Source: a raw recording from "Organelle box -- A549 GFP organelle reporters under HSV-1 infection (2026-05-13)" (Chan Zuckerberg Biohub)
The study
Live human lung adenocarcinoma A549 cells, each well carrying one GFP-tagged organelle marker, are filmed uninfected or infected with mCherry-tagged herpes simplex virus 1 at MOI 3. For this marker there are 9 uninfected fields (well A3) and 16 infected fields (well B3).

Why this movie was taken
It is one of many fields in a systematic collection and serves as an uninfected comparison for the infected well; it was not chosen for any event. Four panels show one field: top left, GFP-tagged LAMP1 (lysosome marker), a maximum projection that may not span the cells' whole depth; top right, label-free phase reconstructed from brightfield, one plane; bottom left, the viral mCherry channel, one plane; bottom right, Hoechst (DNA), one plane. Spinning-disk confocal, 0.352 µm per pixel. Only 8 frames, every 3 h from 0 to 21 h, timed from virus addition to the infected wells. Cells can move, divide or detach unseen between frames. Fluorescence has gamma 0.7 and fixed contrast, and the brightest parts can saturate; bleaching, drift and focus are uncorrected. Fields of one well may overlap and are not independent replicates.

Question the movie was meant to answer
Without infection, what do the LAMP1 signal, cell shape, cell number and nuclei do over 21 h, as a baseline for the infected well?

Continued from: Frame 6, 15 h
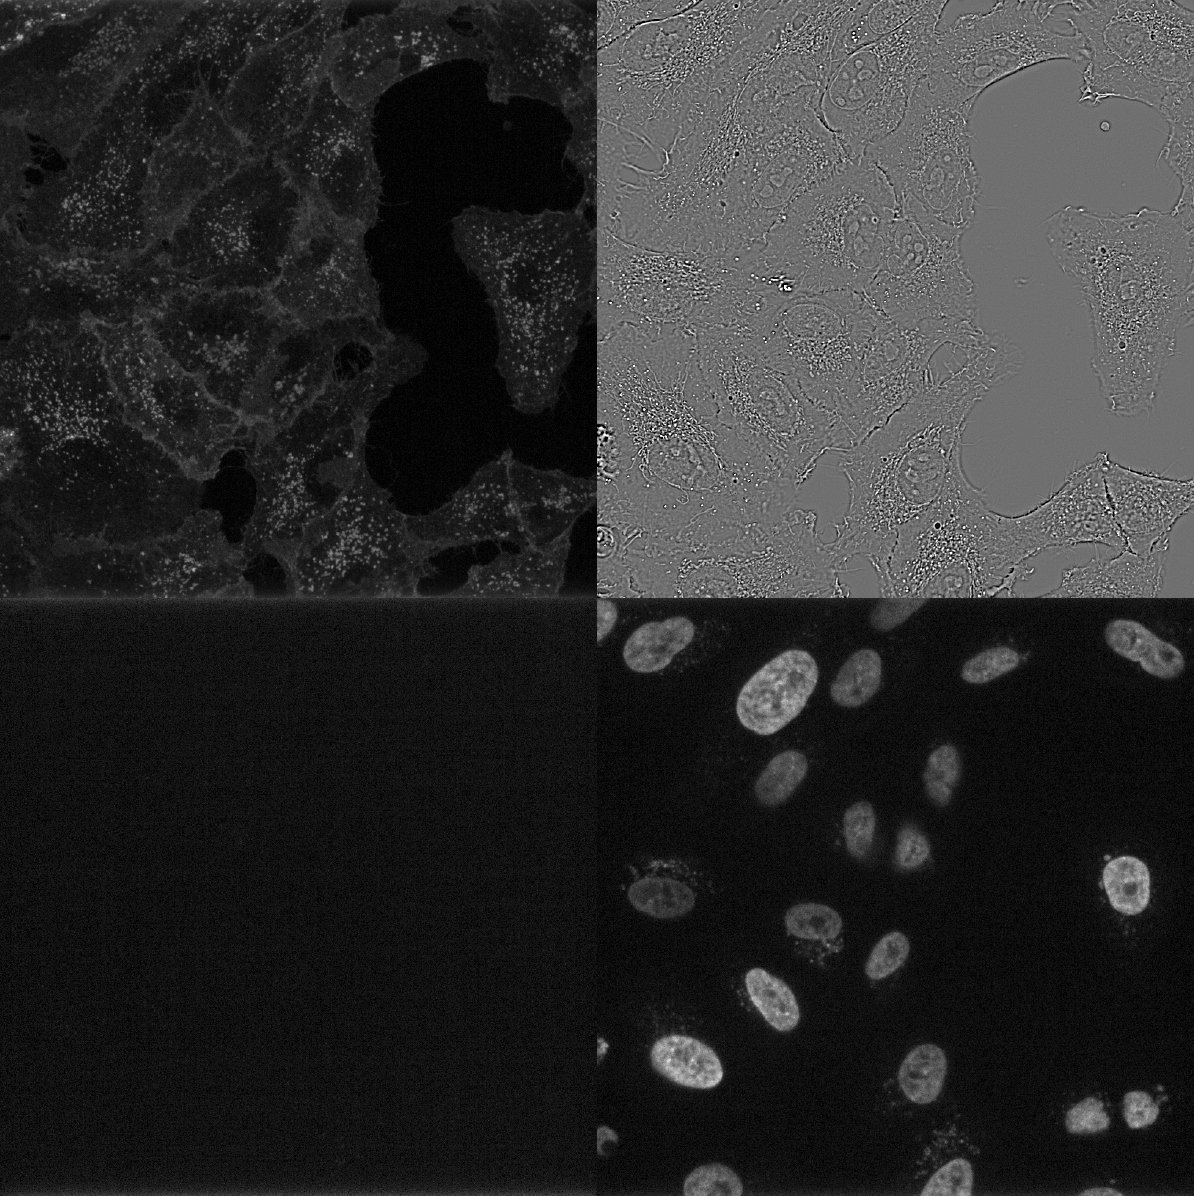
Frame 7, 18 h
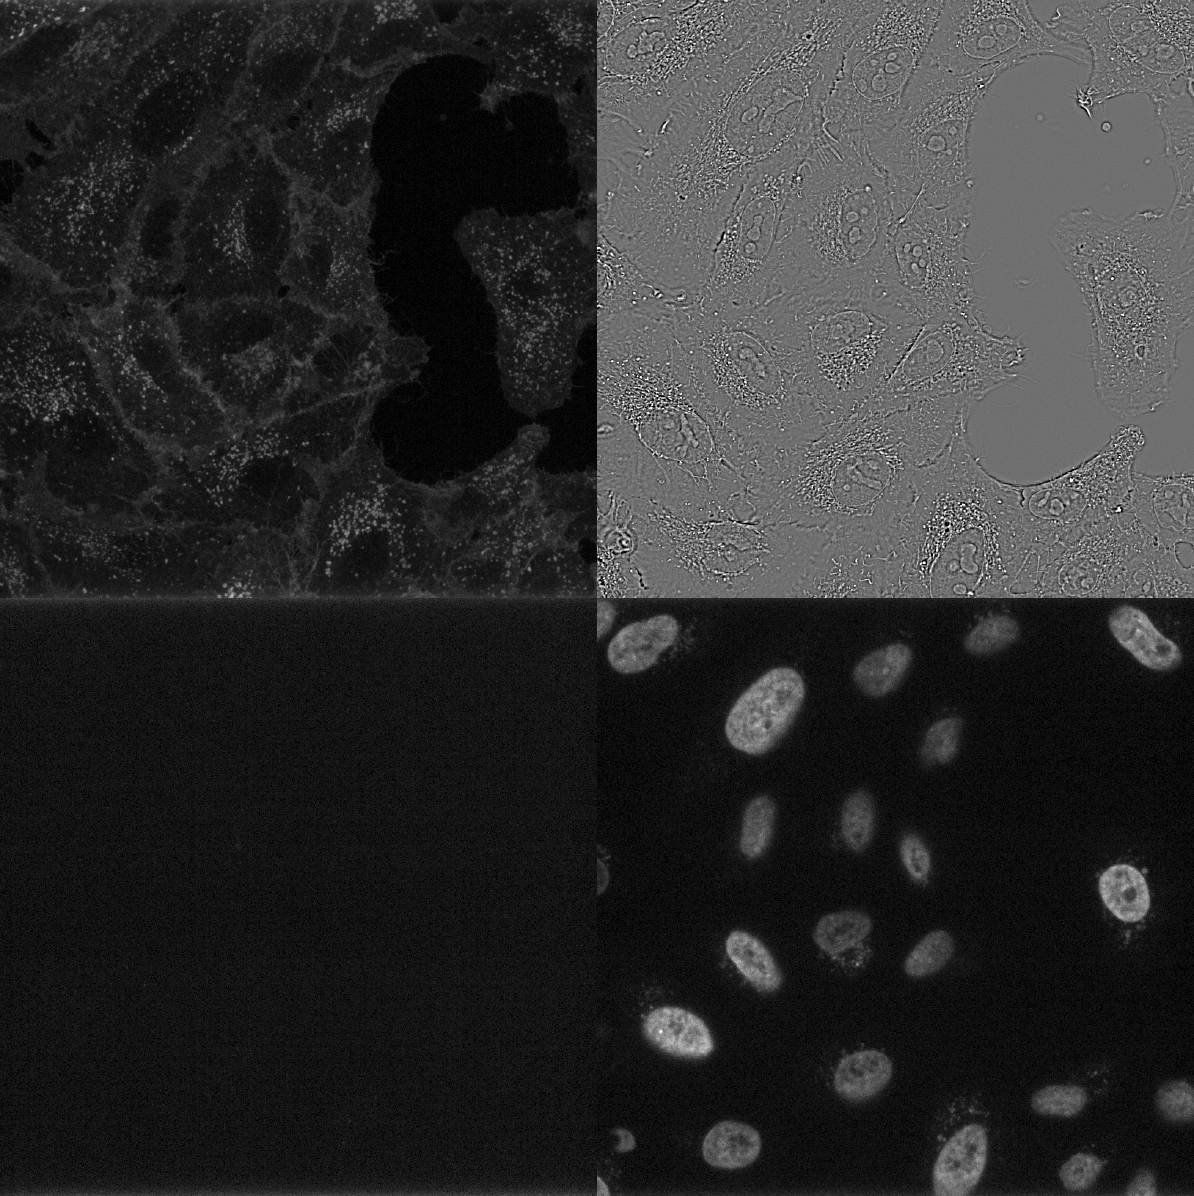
The sheet is sealing its internal gaps, mostly by spreading and rearrangement. The cell that led the centre has swung back, its nucleus moving about 21 µm into the former triangular gap, which its broad body now covers. Its neighbour has shifted outward and occupies the old extension, ending in a ruffled tip, so the leading position seems to have changed hands. The small strand-crossed hole there has closed, as have the gaps along the lower edge.

The recent lower-right daughters have moved apart, with smoother nuclei as expected after mitosis. One sends a lobe almost to the isolated cell. Below them, where one nucleus was cut by the edge before, two small nuclei now lie, through entry or an unseen division.

The left-edge body now lies fully in view, a ring about 10 µm across with a small chromatin crescent. This is not a mitotic figure and probably marks a dying cell or engulfed nuclear remnant, but its Hoechst signal is no brighter than in ordinary nuclei, so condensed apoptotic chromatin is not shown. LAMP1 puncta stay discrete, capping one lower nucleus; borders stand out more because the puncta have dimmed faster than the diffuse signal. Viral mCherry remains undetectable.

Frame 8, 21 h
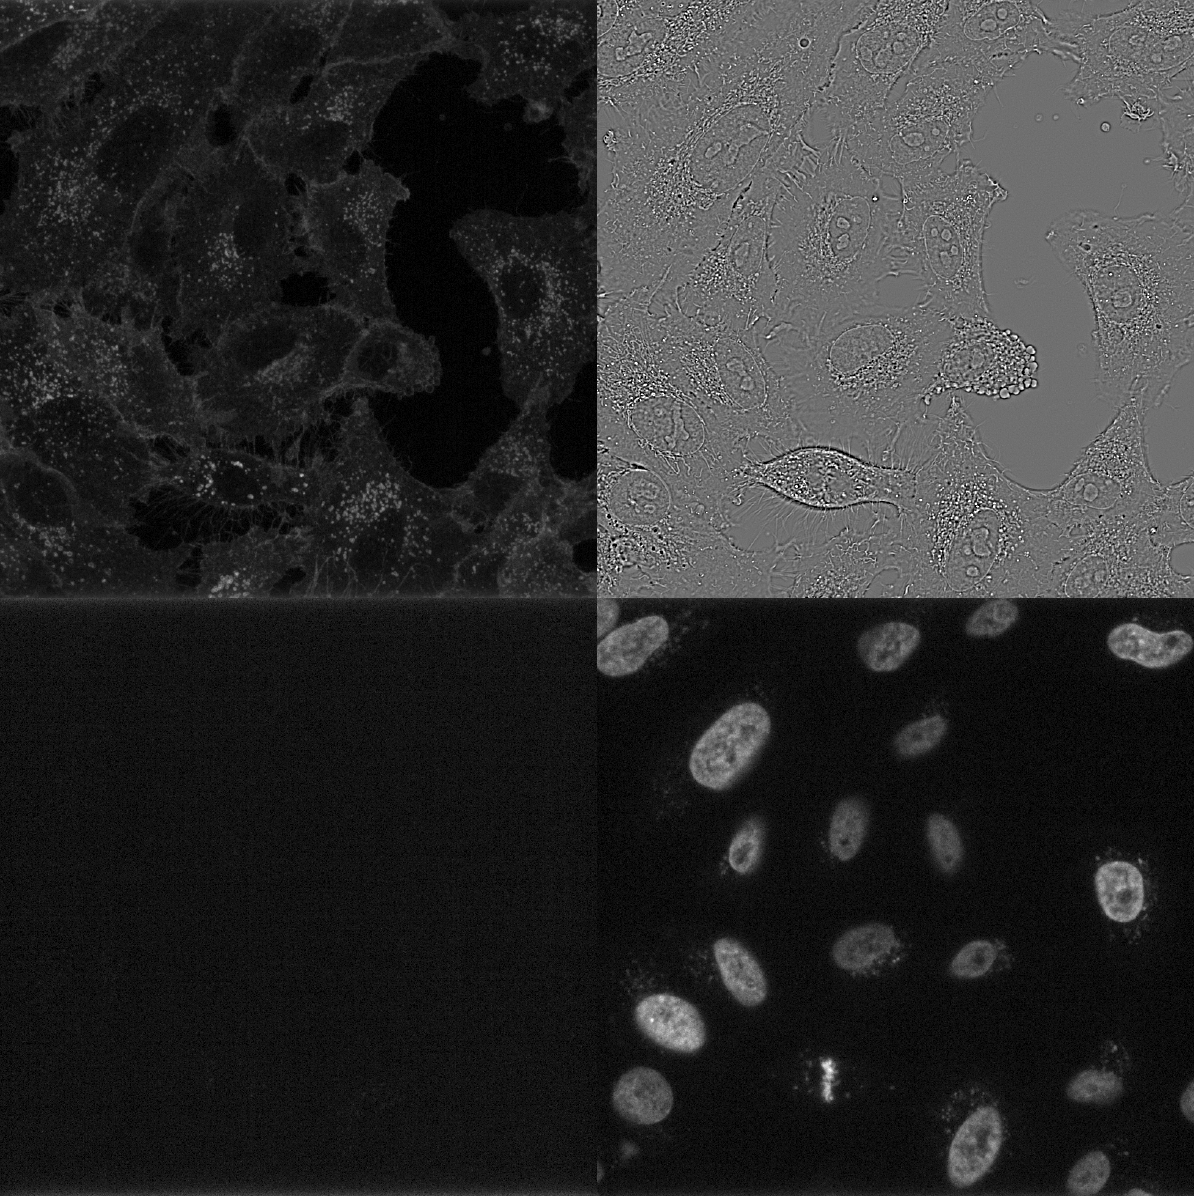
The cell that swung back from the leading position has entered mitosis: its smooth interphase nucleus is now a narrow, bright bar of condensed DNA, very probably a metaphase plate seen edge-on. Its body has drawn in to a compact spindle shape, with the plate across its long axis, so the daughters would probably separate along that axis. LAMP1-bearing retraction fibres still tether it across newly opened gaps. It shows fewer LAMP1 puncta than at 18 h, and the brightest are about 1.5 times brighter despite general dimming, as in the bright puncta of the 0 h mitotic cell. Stacking in a thicker cell or lysosome clustering could explain this.

Gap sealing was thus reversible: other gaps have also reopened, and the ruffled leader has contracted and blebbed around an uncondensed nucleus of nearly unchanged area, while its upper neighbour broadens. The lower-right daughter now meets the formerly isolated cell. The left-edge crescent has faded to a dim speck, fitting breakdown or a focus change. It now lies near a neighbour's nucleus among enlarged, ring-like LAMP1 compartments, so it may be undergoing digestion after engulfment, but overlap is also possible. The upper-right nucleus is kidney-shaped, favouring one deformable nucleus.

LAMP1 elsewhere stays punctate and viral mCherry undetectable, so division, local gaps and blebbing all occur without virus.

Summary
These A549 cells form a loosely joined epithelial sheet that divides, spreads and pulls on itself without virus. GFP-LAMP1 lysosomes stay as separate, often perinuclear puncta. At 0 h one cell was in metaphase; by 3 h two small nuclei flanked its former site. Similar replacements of one nucleus by two, each with about half to two-thirds of the original area, suggest further divisions at 3–6 h beside the upper gap, 6–9 h in the centre and 12–15 h at lower right. The former leading cell was in metaphase at 21 h. No split was seen directly. Both presumed daughters in each case carried LAMP1 puncta, so lysosomes were probably shared out. Between divisions, cells moved into open substrate, met neighbours across the lower gap by 12 h, broadened their upper-edge contact by 15 h and sealed most internal gaps by 18 h. Some gaps reopened by 21 h as one cell drew in for mitosis and another contracted and blebbed. The isolated cell's blebbing, slight at 0 h and strongest at 3 h, had largely reversed by 6 h. One left-edge body with a small chromatin crescent at 15–18 h was probably a dying cell or engulfed remnant.

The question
The movie answers this partly. LAMP1 remains punctate in interphase cells from 0 to 21 h, with changing local clustering and brighter puncta in mitotic cells. Its signal per cell area falls by about 45%. Similar steady falls occur in another uninfected field and an infected one, so bleaching or another imaging cause is likely, and protein loss cannot be read from it. Allowing for the dimming, total puncta number stays roughly steady while density falls about a fifth. Cells flatten, migrate and bleb reversibly, and cover rises from about 59% to 84% of the field. Visible nuclei rise from roughly 18 to 23 counting edge nuclei; division and traffic across the field edge both contribute. Most nuclei stay smooth or deformable, with condensed plates at 0 and 21 h. Viral mCherry is undetectable throughout, whereas an infected field becomes clearly positive from 12 h. One field with 3 h gaps cannot give division or death rates.

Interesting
1. Metaphase cells at 0 and 21 h had brighter LAMP1 puncta than neighbours, and the second had fewer than at 18 h. Lysosomes may cluster or fuse, or merely stack in a thicker cell; the puncta are not clearly wider than equally bright ones elsewhere. In U2OS cells, lysosomes enlarge in mitosis (PMC8909281). The brightness pattern is clear but rests on two cells; its cause is uncertain. Minute-scale z-stacks with lysosome volume measurements would test it.

2. Hoechst specks lay beside several nuclei from 0 h, and from 3 h about 75–90% lay on LAMP1 puncta, well above chance. Most bright LAMP1 puncta carry none, so simple GFP bleed-through is unlikely. Lysosomes can trap some weak-base drugs (PMC7352242), and Hoechst has protonatable nitrogens (PMC7674423), so dye trapping is likely; lysosomal autofluorescence or digested DNA remain possible, and mitochondrial DNA or contamination less so. Undyed controls, LysoTracker colocalisation, bafilomycin and a mycoplasma test would separate these.

3. Blebbing reversed in the isolated cell (3–6 h) and in the presumed sisters at the upper gap (6–9 h), and another cell blebbed at 21 h with an uncondensed nucleus. Transient cortical contraction is likely, postmitotic in the sisters; light or dye stress could contribute elsewhere. The recoveries are clear, the trigger unknown. Myosin imaging, ROCK inhibition, a caspase reporter and reduced illumination would help, and blebbing alone should not be scored as infection.

